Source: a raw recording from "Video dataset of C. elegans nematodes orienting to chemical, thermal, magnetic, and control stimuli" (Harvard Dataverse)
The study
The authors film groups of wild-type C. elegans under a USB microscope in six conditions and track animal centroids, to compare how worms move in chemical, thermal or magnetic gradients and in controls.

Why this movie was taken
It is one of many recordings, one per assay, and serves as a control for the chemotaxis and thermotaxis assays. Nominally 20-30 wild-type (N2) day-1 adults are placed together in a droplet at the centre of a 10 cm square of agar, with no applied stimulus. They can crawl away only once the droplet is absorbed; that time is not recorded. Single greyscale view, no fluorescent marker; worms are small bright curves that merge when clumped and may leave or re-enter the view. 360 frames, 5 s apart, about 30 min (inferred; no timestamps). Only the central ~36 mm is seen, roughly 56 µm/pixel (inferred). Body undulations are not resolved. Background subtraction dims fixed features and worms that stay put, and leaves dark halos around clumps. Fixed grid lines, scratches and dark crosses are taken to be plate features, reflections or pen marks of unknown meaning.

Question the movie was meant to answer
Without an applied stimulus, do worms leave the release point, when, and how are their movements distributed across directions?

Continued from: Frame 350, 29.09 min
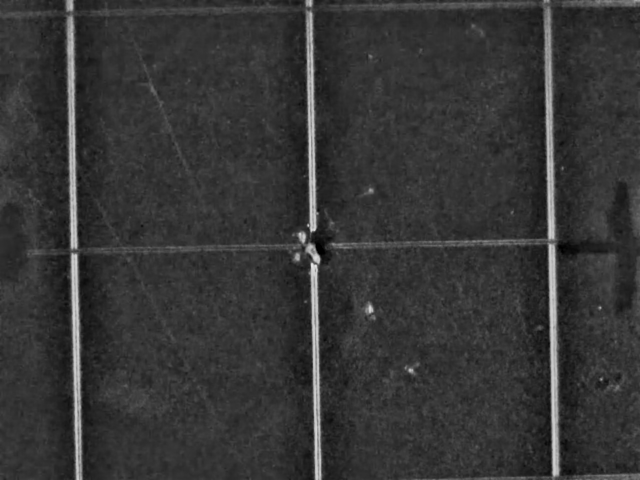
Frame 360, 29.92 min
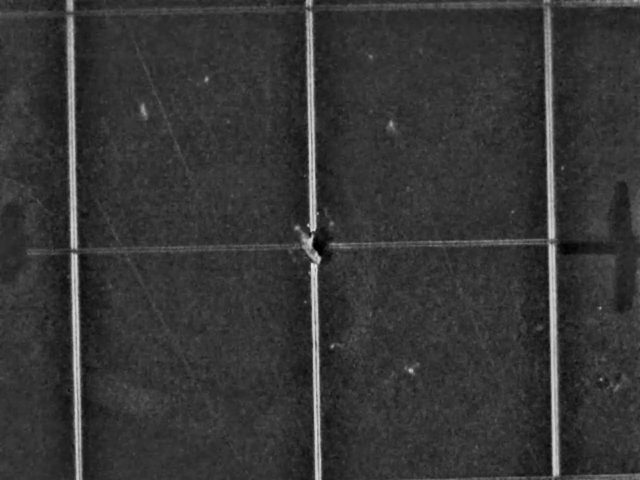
The group gains worms back as well as losing them, so release is still partial as the recording nears its end. The body at the lower left edge, the worm that had climbed the grid line, merges with the mass by about 29.3 min, supporting its suspected return. The body at upper left stays joined to the mass, bending and re-extending until it draws in by about 29.7 min, so it looks more like a packed worm reaching out than a separate return. By 29.92 min a slender body again reaches out at upper left, so packed worms are still pushing, though none separates.

The free worms steer independently. The right-hand worm stalls for about 10 s, then turns down and left at roughly 0.1 mm/s, so its straight run ends. The upper-right worm climbs about 3.5 mm, then veers left, while the far-right worm leaves through the upper border. At upper left, two worms come within about 1 mm and diverge: if linked correctly, one doubles back locally while the other runs right and up. Their earlier fading was probably a subtraction effect.

The lower-right worm stays put. These headings suggest undirected search, but repeated visits to the group and small numbers cannot exclude bias.

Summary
Each worm crawls by passing dorsoventral bends along its body and steers by reversals and turns. Here that ability was gated by release from the central group. Four worms were already crawling outside when filming began. The rest stayed packed in about 2 mm, reshaping continually and so alive, probably held by droplet liquid, although none was visible.

One worm slipped out at about 1.3 min and met a worm already outside; one of the two ran off and the other joined the group by 2.25 min. No further escape was seen until 11.9-12.3 min, when two worms left separately: one ranged widely and the other looped nearby. A third came out only briefly at 13.1-13.25 min. From about 19 min departures quickened, and by 24.0 min three worms had made runs of several millimetres. The group loosened into slender bodies at 26.4 min but was compact, though smaller, by 27.2 min. Until the end, worms left while others returned. Free worms mostly ran at 0.1-0.25 mm/s, pausing, curling and turning back, as expected of off-food search. A bunched group remained at 29.92 min.

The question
The movie answers this partly. Worms do leave without a stimulus: the mass is still rounded at 13.67 min with two recent escapees, and several worms are outside it at 23.09 and 28.42 min. Apart from the single escape at 1.3 min, departures are late, gradual and incomplete, since a group persists at 29.92 min. Two other controls of the set likewise keep most worms near the centre at first and some to the end. This delay cannot be read as reluctance to move, because droplet absorption was not recorded.

Early exits leaned left, then worms left upward, rightward and downward, with curved paths and returns. Free worms still lay left of the group in about 70% of sightings after 11.9 min, falling from nearly all at first to about 60% after 24 min. These are repeated sightings of a few worms, not independent choices, and in the two other controls the free worms lay mostly right, or about evenly. I saw no sustained shared heading, but animals are few, exchange identities in the mass and leave the view, so a modest bias cannot be excluded. In other work single worms off food can hold a course for tens of minutes without a stimulus, yet with no common direction [PMC3818405].

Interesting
1. Worms return to the group (2.25, 13.42 and about 29.3 min), and one circles it closely without entering (26.6-27.3 min). This could reflect attraction to worms or residue, contact, residual liquid, or chance looping. Confidence is high that returns occur, low about cause. Individually marked worms, with the group replaced by a blank droplet or conditioned liquid, would separate these.

2. One lower-right worm crawled about 4 mm early, then from about 2.4 min crept less than 2 mm, in a few short bouts with changes of posture. It could be resting, injured, or held by a local agar or moisture feature. Confidence is high for its persistence (assuming one animal), low for cause. Higher magnification, gentle touch and placing other worms there would help.

3. Free worms curl into compact or ring shapes before new headings (15.50, 26.00 and 28.00 min), lasting up to about 20 s. These may be omega turns, though that is long for one turn and may include pausing. Confidence is moderate for reorientation, low for turn type. Faster, higher-resolution filming could resolve it, as could turn-defective mutants.

